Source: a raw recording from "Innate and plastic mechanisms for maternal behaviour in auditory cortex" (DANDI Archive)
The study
Mouse pups away from the nest emit ultrasonic distress calls, and virgin females can learn to retrieve them while co-housed with a mother and litter. The authors imaged calcium in excitatory or inhibitory neurons of female auditory cortex during tones, pup calls and altered calls, to ask how much sensitivity to calls is innate and how experience and oxytocin shape it.

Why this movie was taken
It is one of many recordings made to compare sound responses across cell types, experience and call tempo. Here a co-housed virgin female (C57BL/6) heard pup calls morphed in tempo (changed inter-syllable interval). The session name contains '71bset' and a list of numbers, which the record does not explain. Two-photon imaging, left auditory cortex in vivo; one grey panel shows a calcium indicator (type not recorded) in inhibitory neurons, brighter as calcium rises with firing. Sound times are not stored, so brightening cannot be tied to a call. Raw frames 825-1058 of 2020, about 3.9 per second; 58.11 s shown. Running mean of 7 frames (1.8 s) blurs fast changes; also smoothed spatially. Fine flicker is photon noise; motion and bleaching are uncorrected. Scale unknown; view may be rotated or mirrored. The excerpt was not chosen for its content and may be uneventful.

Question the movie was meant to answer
Do inhibitory neurons in an experienced female's auditory cortex change activity while tempo-morphed pup calls are played, and which ones?

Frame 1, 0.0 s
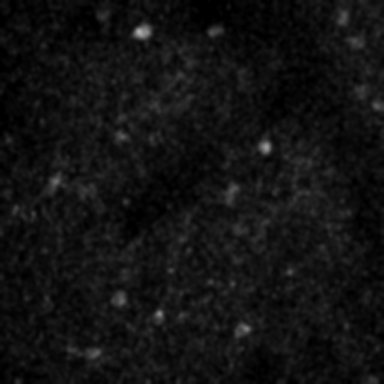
We are looking into the auditory cortex of a virgin female who has lived with a mother and litter, where GABA-releasing interneurons carry a calcium indicator. These cells are a minority in cortex, which fits the dozen or more scattered somata standing out from a dim mesh, probably their dendrites and axons plus out-of-focus cells. The unlabelled excitatory neurons fill much of the space between them but are invisible here. The dark diagonal strip through the middle is probably the shadow of a blood vessel.

When an interneuron fires, voltage-gated channels admit calcium and the indicator brightens, then fades over about a second or more as calcium is pumped out. In other work, such inhibition sharpens the timing of excitatory responses, and pairing with oxytocin shifts its balance with excitation, so interneurons could help set which call tempos drive the cortex. Calls with altered inter-syllable intervals probe that tuning.

At this moment a few somata are bright, notably one near the upper edge and one beside the vessel-like strip, while most are faint. A single frame cannot separate ongoing firing from high indicator expression, so these levels serve as the starting point. The close-up region holds only weakly fluorescent cells and neuropil, with no clearly active soma.

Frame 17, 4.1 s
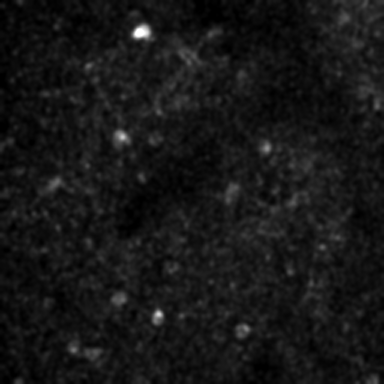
Several interneurons probably raise their calcium at the start and then part ways, so the inhibitory population is not moving as one. The close-up soma, the upper-edge cell, the small low soma and, more modestly, the cell beside the vessel-like strip all brighten over the first 1.5 s. The strip-side cell then falls by almost half. The close-up soma sags and climbs again by 4.1 s to about three times its starting level, and the upper-edge cell follows the same dip and second rise. The small low soma only slips back a little. Two rises within 4 s are slower than a single brief transient and probably reflect renewed firing. Thin processes beside the close-up soma show briefly during the first rise, as they would if calcium also entered its dendrites.

Some of this could be tissue moving in depth: faint ring-shaped somata emerge, their dark centres probably nuclei that exclude indicator, and upper-right cells brighten with the first rise and then fade into haze. The second rise of the close-up and upper-edge cells, with the upper-right cells already dim, is harder to explain that way, but calls cannot be assigned as its cause.

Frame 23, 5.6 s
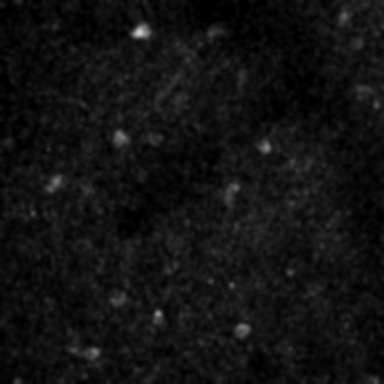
Calcium is probably falling in the interneurons that were brightest, as their firing slows and they pump calcium out. The small low soma is already declining at 4.1 s and loses nearly half its signal by 5.6 s. The upper-edge cell and the bright soma between it and the vessel-like strip stay high until about 4.6-4.9 s, then lose some 40% within a second, keeping step with each other as they did on the way up. Averaging would smooth a sharper drop.

The decline is not shared by every cell. The cell beside the vessel-like strip stays level, the elongated soma to the left gains slightly, and one of the adjacent pair near the lower edge brightens as its partner fades.

Part of this is probably tissue movement in depth. The crossing processes and surrounding neuropil fade while somata at the upper right regain some definition. The matched time course of the upper-edge and close-up cells could therefore come from shared input or from lying at a similar depth, and the dimming cannot be read as the end of a call response.

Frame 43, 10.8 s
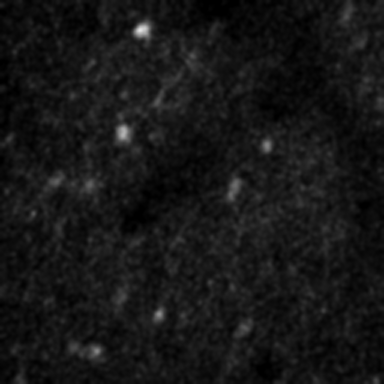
Several interneurons probably raise their calcium during a spell of relatively steady tissue. The upper-edge cell and the soma between it and the vessel-like strip both reach their low point near 6.9 s and begin to recover together. The upper-edge cell doubles by about 8.7 s and stays high. The compact soma across the strip climbs from about 7 s, peaks near 8.2-9.0 s and fades, and the small low soma follows a similar course. Ring-shaped somata low in the field keep their form meanwhile, so renewed firing followed by calcium clearance is a reasonable reading. The left elongated soma halves over the same seconds, however, so depth may not be perfectly constant, and shared timing does not show that a call drove the rises.

The last jump is less trustworthy. The middle soma, which showed a thin process during its partial recovery near 7.4-8.2 s, brightens abruptly by 10.8 s. At that moment a straight process sharpens, ring-shaped somata smear, upper-right cells blur and the whole field begins to slide, so the tissue has moved. Similar changes accompanied this soma's earlier high and low states, which weakens my earlier preference for firing over drift.

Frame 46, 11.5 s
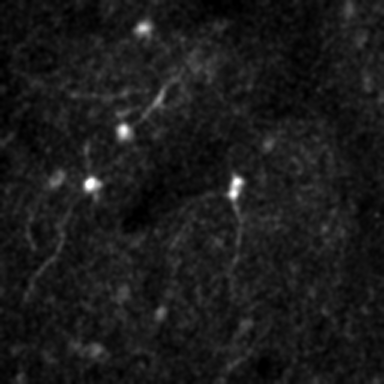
The cortex has probably jolted beneath the objective, bringing a second layer of interneurons and dendrites into the imaged plane. The elongated cell on the far side of the vessel-like strip and the round cell next to the left-hand ring-shaped soma rise from modest levels at 10.8 s to among the brightest in the field by 11.5 s. The whole field slides in one direction as they do so, and the sharpening starts in many places at once: the process near the middle soma, a horizontal one above it, a curved one at the lower left and one leaving the elongated cell. Firing in two cells would not reveal branches scattered across the field or move the tissue. The rise takes about as long as the averaging window, as an abrupt step would.

The compact soma across the strip, the small low soma and the upper-edge cell dim, as expected if they are leaving the plane.

The two newly bright cells may also be firing, which would add to their signal, but nothing here separates that from focus. A startle or posture change could have moved the brain; a call cannot be assigned as its cause.

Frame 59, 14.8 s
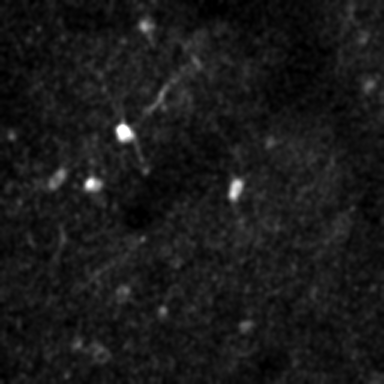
The middle interneuron probably fires strongly while the tissue sits at its new depth. Its soma sags until about 12.9 s, then roughly doubles to the brightest in the field by 14.8 s as a process leading from it toward the vessel-like strip lights up, as expected if spikes carry calcium into a dendrite. The field stays laterally still during that climb, and the neighbouring long process keeps about the same signal while the soma doubles, so a jolt like the one before is an unlikely cause. The climb is no longer than the averaging allows, so its onset may be sharp.

The elongated and round cells reach their peak near 12.5-13 s and hold to about 13.8 s, then dim by 14.8 s. Calcium clearance could contribute, but the plane is probably creeping too: the horizontal process and the round cell's upper process fade by 13.3-14 s while that soma is still bright, another oblique process appears lower down, and the elongated cell's dendrite fades before its soma. Slow depth drift may therefore add to the middle soma's rise, and no call can be assigned.

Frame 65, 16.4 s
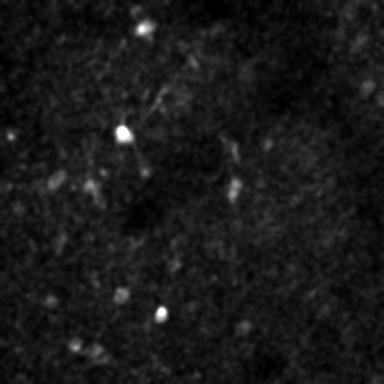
The tissue is probably sliding back toward its first depth, returning earlier interneurons to the plane while the middle soma stays bright. The round and elongated cells lose much of their remaining signal. Meanwhile the small low soma climbs from faint at 14.8 s to among the brightest in the field by 16.4 s, and the upper-edge cell rises alongside it. Other cells appear with them: one at the left edge, one of the adjacent pair near the lower edge and a faint soma above the small low one. That breadth, with the field moving back, points to focus as the main cause. The small soma's rise is much the largest, so firing may add to it, but small bright somata are also the most sensitive to depth, and averaging would stretch one abrupt shift into this ramp.

The middle soma is different. It holds near its peak through most of the slide, even as its strip-ward dendrite begins to weaken and the long process fades, which suits calcium still raised from the firing suggested at 14.8 s.

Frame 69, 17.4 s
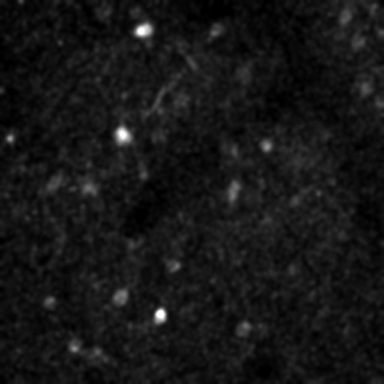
The plane of focus is probably still returning, so most of this interval's change cannot be credited to firing. The middle soma and round interneuron lose signal steadily along with their nearby processes, and the ring-shaped cell beside them blurs. Meanwhile faint somata emerge near the upper edge and at the upper right, the oblique processes above the middle soma sharpen, and many cells shift slightly the same way. Calcium clearance could add to the middle soma's decline, but would not bring quiet somata into view or move cells together.

The compact soma across the vessel-like strip re-emerges, about doubling but still well below its level near 8 s, while the upper-edge cell stays bright and the small low soma has just passed its peak. These three, which rose together near 8 s, are therefore at different points now. The upper-edge cell was also high around 4 s, when the upper-right cells were hazy rather than distinct. Its brightness therefore does not simply follow one depth, which modestly favours real activity there, though not a call response.

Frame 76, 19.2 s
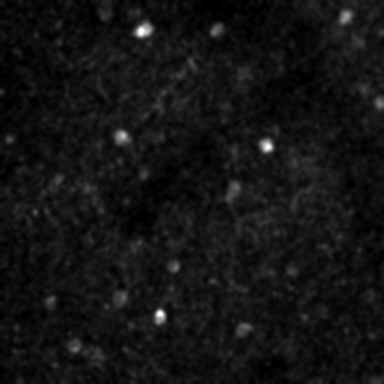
The shift in focal depth proposed at 17.4 s probably continues, bringing some interneurons into the imaged plane as others leave it. The round and ring-shaped cells on the left fade almost into the neuropil, the middle soma and the left-edge soma dim, and the oblique processes break up. Meanwhile cells at the upper right and right edge become compact and bright.

The compact soma across the vessel-like strip more than doubles in brightness in a steady climb that continues after the field has stopped sliding near 17.7 s. Continued firing could build up its calcium this way, but it was also high near 8-9 s, before the upper-right cells blurred, so its signal may partly follow depth.

The elongated interneuron is telling: a thin process appears below it from about 18.4 s while its soma dims. Spike-driven calcium entry would not readily explain that mismatch, so a brightening dendrite is not by itself evidence of firing in this recording. The upper-edge cell stays high throughout while the small low soma loses about a quarter, consistent with sustained activity but not proof of it.

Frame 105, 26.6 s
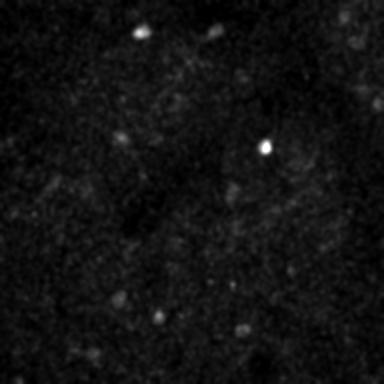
The compact interneuron across the vessel-like strip probably fires in two bouts, its calcium peaking near 20.5-21.8 s, falling to about a third by 24.8 s, then recovering sharply by 26.6 s. Depth explains part of this, since the upper-right somata blur during the trough and partly re-emerge at the end. But those cells stay well below their 19.2 s level, while the compact soma returns to within about 15% of its peak, so renewed firing is likely.

The upper-edge and middle somata form a different pair. Both bottom out near 23.3 s and rise together to about 24.8-25.3 s, just as the compact soma reaches its low point. The small low soma dims to 23.0 s and does not recover. The cells that brightened together near 8 s are thus not one fixed group.

Depth is not excluded for the pair's rise, because the middle soma's strip-ward process and the left-edge soma reappear with it near 24.1 s. The plane is not the one seen at 14.8 s, since the round cell, the bright elongated cell and the long process are absent, so the middle soma's brightness cannot be compared directly between those times. No call can be assigned.

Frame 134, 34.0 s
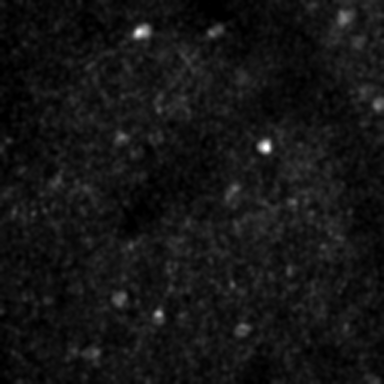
The compact interneuron across the vessel-like strip probably ends its bout, clears calcium, then partly resumes. Its soma holds its high level until about 27.4 s, falls to about a third by 29.4 s, then recovers in two steps, near 31.5 s and 34.0 s, without regaining its earlier peak. The elongated interneuron close by holds nearly steady through the trough, as does the ring-shaped cell low in the field, so this is not a general loss of signal.

Depth probably contributes a good deal. The upper-edge cell, its neighbour and the topmost upper-right soma fall by half or more to the same trough, and all rise again near 31.5 s and 34.0 s in step with the compact soma. Yet the topmost upper-right soma ends about twice as bright as at 26.6 s while the compact soma ends dimmer, so focus alone is unlikely to set both, which gives some support to real firing at 26.6 s.

The small low soma keeps its signal through the trough and weakens later, around 31.5-32.8 s, so it again goes its own way. The repeated rises could be spontaneous or sound-driven.

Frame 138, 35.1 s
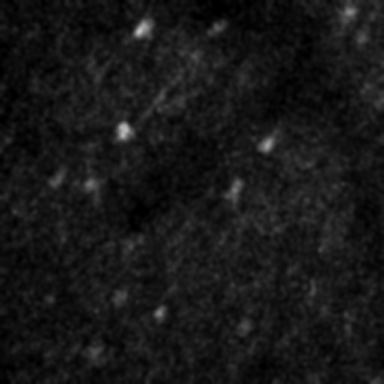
The tissue has probably shifted again, carrying one set of interneurons into the imaged plane and others out. The middle soma brightens steeply by 34.8 s and then more slowly, and a long straight process beside it emerges by 35.1 s. The round cell on the left appears from near background, and the elongated interneuron gains signal along with a process below it. Meanwhile the compact soma dims and changes from round to elongated as a process sharpens at its side. The low ring-shaped and right-edge cells fade, and the whole field slides in the same direction as at 11 s. Calcium entry could brighten a soma and its dendrite, but would not reshape a neighbour or move the field. Averaging could stretch one abrupt jolt into this ramp.

The middle soma may also be firing, given its large rise, though it brightened at the same point of the 11 s jolt. That the round and elongated cells, the long process and a fall in the compact soma all recur with a second slide of the field strengthens the view that they belong to a different depth.

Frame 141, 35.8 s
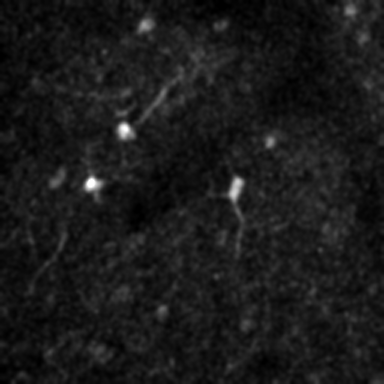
The tissue is probably still settling into the depth it began moving to near 35 s, so a different set of interneurons and dendrites now lies in focus. The round cell climbs steadily from modest to the brightest in the field, and the elongated interneuron fills out, with a kinked process joined to its lower pole and a fainter side branch, probably its dendrites. Over the same frames the compact soma shrinks and dims, and the upper-edge and small low cells fade.

Processes also emerge far from any bright soma, including a curved one at the lower left and short segments above the middle soma. Firing in two or three cells would not reveal these. The straight process sharpens more than the middle soma brightens and stops just short of it, so it may belong to another cell.

The round cell's outsized rise could include real calcium entry, but its shared timing with the newly visible processes means firing cannot be separated from focus here.

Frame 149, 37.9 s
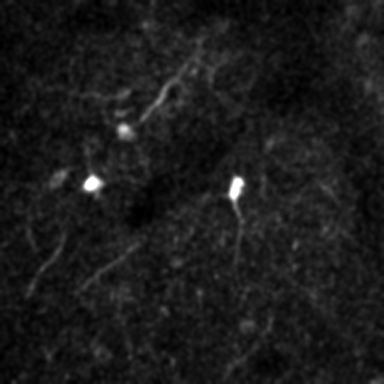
The tissue has probably come to rest at the same second depth it visited near 12-13 s, and creeps through a succession of interneuron branches there. The field stops sliding by about 36 s, and the round and elongated cells, the horizontal and curved processes and the middle soma regain much the same appearance and brightness as then. A long process above the middle soma is clearest near 36.6-37.1 s and then weakens, as does a branch beside the round cell. An oblique process low on the left emerges from about 36.6 s and stays. Meanwhile the upper-edge, compact, small low and topmost upper-right somata sink toward background.

The round and elongated interneurons brighten further, then level off near the display maximum, which may hide later changes. The round cell's small bright core becomes a fuller soma, as expected if the plane nears its middle, while the elongated cell's side branch fades. Sustained firing could add to both rises but cannot be isolated.

The middle soma dims mostly by 36.6 s and then holds. The neighbouring process, now visibly bent and longer, stays bright and still stops short of it, strengthening the case that it belongs to another cell.

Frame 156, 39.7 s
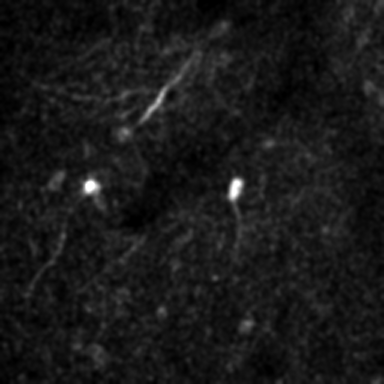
The imaged plane is probably still moving through the tissue, now leaving the middle soma while bringing more interneuron branches into focus. That soma fades steadily from moderately bright at 37.9 s to little above background at 39.7 s. Calcium clearance could contribute, but a horizontal process above it lengthens and sharpens over the same period. The long process beside the soma stays bright and becomes crisper, adding to the evidence that it belongs to another cell.

The round interneuron shrinks to a smaller bright core. Its upper branch weakens as a short one emerges from its lower side, as expected if the plane has passed the soma's middle and meets different dendrites. The elongated cell loses only a little signal, so both may still hold raised calcium, though strong indicator expression would look the same.

From about 39.2 s, a faint stretch links the curved lower-left process toward the round cell, so my 35.8 s use of it as a branch unrelated to any bright soma may be wrong.

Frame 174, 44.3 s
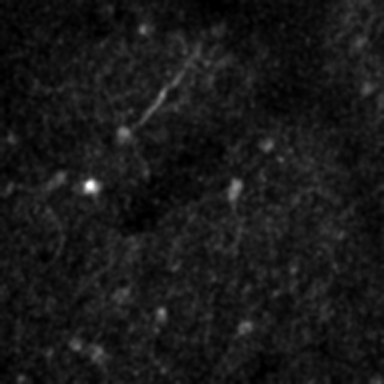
The imaged plane probably stays within its second depth for most of this interval and begins to return to the first only in the last half second, while the elongated interneuron may be clearing calcium. The horizontal process and the curved lower-left branch fade first, mostly by 42.0 s, so the plane is creeping. The upper-edge cell is only a faint spot until about 44 s, and the compact and small low somata start to regain definition at 44.0-44.3 s, when the field begins to slide back.

The elongated soma loses about half of its signal by 42.0 s and then changes little, keeping its outline as it dims, while the round cell loses far less over the same seconds and the field stays laterally still. Focus could affect the two differently, but an early fall without loss of shape suits reduced firing and calcium clearance in the elongated cell.

The long process weakens slowly to about half as the middle soma changes little, and from about 41-42 s a faint link nearly closes the gap between them. My earlier assignment of this process to another cell is therefore doubtful; it may be the middle soma's own dendrite.

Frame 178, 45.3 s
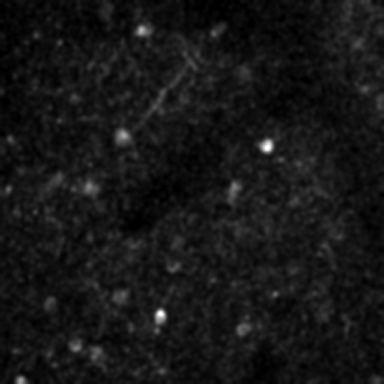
The imaged plane has probably returned most of the way to its pre-35 s depth, reversing that earlier exchange of interneurons. The round cell falls steadily from the brightest in the field to a dim, ragged soma, while the elongated cell narrows and loses its lower dendrite. Over the same second the compact, small low and upper-edge somata brighten, faint somata emerge at the lower left and near the upper edge, and many cells shift slightly. Because the round cell's signal came and went with these two shifts, its long bright period was probably mostly focus rather than sustained firing.

The compact soma's several-fold rise and the small low soma's steady gain far exceed the modest changes in the ring-shaped cells, so calcium entry may add to them. However, small bright somata are also very sensitive to depth, and averaging could stretch one jolt into this ramp.

The long process fades as the middle soma brightens, so they do not change together, and whether it is that cell's dendrite stays unresolved.

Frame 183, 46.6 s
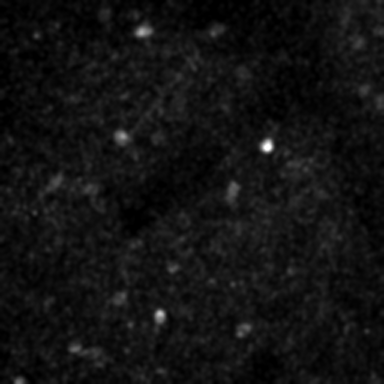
The tissue is probably settling at a depth close to its pre-35 s one, and most of the fading here is that adjustment rather than interneurons falling silent. The small low soma holds until about 45.8 s, then loses about a third of its signal by 46.6 s without moving or changing outline. Its fall is not private to it: one of the adjacent pair near the lower edge, the faint soma above it and the middle soma dim in the same second, and the round cell sinks further toward the neuropil. Reduced firing in the small soma may contribute but cannot be separated.

The compact soma stays bright throughout, peaking near 45.8 s and easing slightly, and the upper-edge cell holds roughly level, so those two do not follow the common fade as closely. Sustained firing in the compact cell would fit.

The long process nearly vanishes while the middle soma loses only about a quarter, so it is probably leaving the plane rather than losing calcium with that cell. Its faint remnant now points close to the soma, which modestly favours its being that cell's dendrite.

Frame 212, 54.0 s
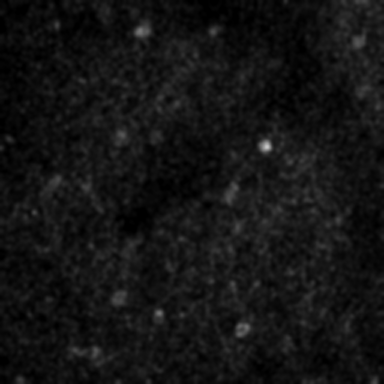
The compact interneuron probably keeps firing for several seconds while its surroundings fade, then quiets near the end. The middle soma loses about half of its signal by 49.2 s and stays faint, and the small low soma levels off low near 49-50 s. Over the same seconds the upper-edge cell, one of the adjacent pair near the lower edge and the faint soma above the small low one also dim, so these early declines probably owe much to the plane still settling; reduced firing may add to them but is not shown.

The compact soma runs against that trend until about 49 s. It then dips slightly near 49.6 s and recovers by 51.2 s, as does the upper-edge cell, before losing about 40% by 54.0 s, when its neighbour the elongated interneuron has weakened only slightly and the low ring-shaped cell has, if anything, brightened. Bleaching or general signal loss is therefore unlikely.

The compact cell's late drop is still not secure: by 54.0 s an upper-right soma sharpens and a thin process replaces the round cell's ragged soma, suggesting another small depth change. None of these declines can be tied to call timing.

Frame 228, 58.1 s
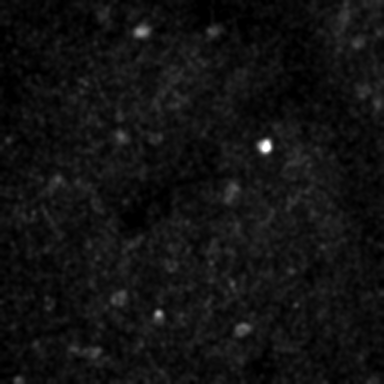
The compact interneuron across the vessel-like strip probably starts a new bout of firing after a pause, though the plane of focus changes at the same time. Its calcium keeps falling until about 55.3 s, then climbs about fourfold by 57 s and stays near the display maximum to 58.1 s. Most of that climb takes no longer than the averaging window, so the true onset could be much sharper. The soma holds its position, the field does not slide as it did near 11 and 35 s, and the elongated interneuron changes little.

A small depth change is nevertheless clear. As the compact cell brightens, one upper-right soma falls by half, the soma beside the upper-edge cell doubles, another soma nearby emerges and fades again, and the low ring-shaped cell's dark centre fills in. The rise is larger than any of these but cannot be called free of movement.

The upper-edge and middle somata rise together ahead of the compact cell, peak near 56.3-57.1 s and fall back, the pairing seen earlier in the movie, while the small low soma gains modestly. Shared input could recruit several of them.

The compact cell is thus a candidate for changing activity in this excerpt, but without sound times this cannot be called a response to tempo-morphed calls.

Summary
Auditory cortical interneurons restrain and time excitatory responses. Calcium enters as they fire, brightening the indicator, and is then cleared. Here a sparse set of interneurons changed signal at different times, while the tissue moved repeatedly in depth.

From 0 to 10 s, the upper-edge, middle, compact and small low somata rose and fell, the upper-edge and middle ones in step. Near 10.5-12 s the tissue jolted sideways by about half the width of the compact soma and evidently in depth, so the round and elongated cells and many scattered dendrites appeared together. The middle soma then roughly doubled while the field was laterally still. By about 18-19 s the earlier plane had largely returned. The compact cell peaked near 21 s, fell to a third by 24.8 s and peaked again near 27 s. From about 34.5 s the same jolt recurred in the same direction, and the second depth lasted until about 44 s. After the return, the middle and small low cells dimmed along with several neighbours, the compact cell dimmed later, and it climbed about fourfold between 55.3 and 57 s.

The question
Partly. Some interneurons probably changed activity, but nothing shows that tempo-morphed calls drove them, because sound times are missing. The compact and middle somata are the strongest candidates. At 16.6 and 45.3 s the background structure matches about as well as any two separate moments in the movie and the round cell is equally bright, yet the middle soma is almost three times brighter at the first time and the compact soma about four times brighter at the second. The compact soma also differs threefold between 4.9 and 26.1 s, another well-matched pair. The match is imperfect, and at such moments some other small somata also differ several-fold, so part of this may still be focus. The upper-edge cell may be active too. The small low cell cannot be separated from depth, because a neighbour near the lower edge brightens and fades with it. The round and elongated cells cannot be judged, and no cell's tempo preference can be read.

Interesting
1. The compact cell brightens in irregular bouts, while the upper-edge and middle cells rise and fall together (correlation about 0.8 outside the jolts) on a different schedule. These could be interneurons with different inputs or state dependence, or somata at different depths. In another recording of this field, during ordinary pup calls, the compact cell also fluctuates widely, so its bouts are not special to altered tempo. I am moderately confident of some firing, not of its cause. Sound-locked, motion-corrected trials with silent controls and subtype labelling would test this.

2. The tissue visits a similar second depth twice, near 11-17 s and 35-45 s, and once more in that other recording, each time with the same sideways slide and the same round cell, elongated cell and dendrites. The animal may have moved: axial shifts of several microns occur in behaving mice, although somata are said to change relatively little over a few microns [PMC7318612], so the shift is large or some firing accompanies it. In auditory cortex, arousal and locomotion also change interneuron activity, subtly and differently from cell to cell [PMC10216262]. The shifts are fairly certain, their origin unknown. Video, running and pupil records with a calcium-insensitive structural label would separate these.

3. The long process and middle soma are mismatched: the soma dominates at 14.8 s, the process at 39.7 s. A slightly different plane is the simplest reading, since the strip-ward dendrite and several other cells also differ between those times; local dendritic calcium or another cell's branch remain possible. Confidence in local signalling is low. A depth stack to trace the process, then fast volumetric imaging of both, would decide.

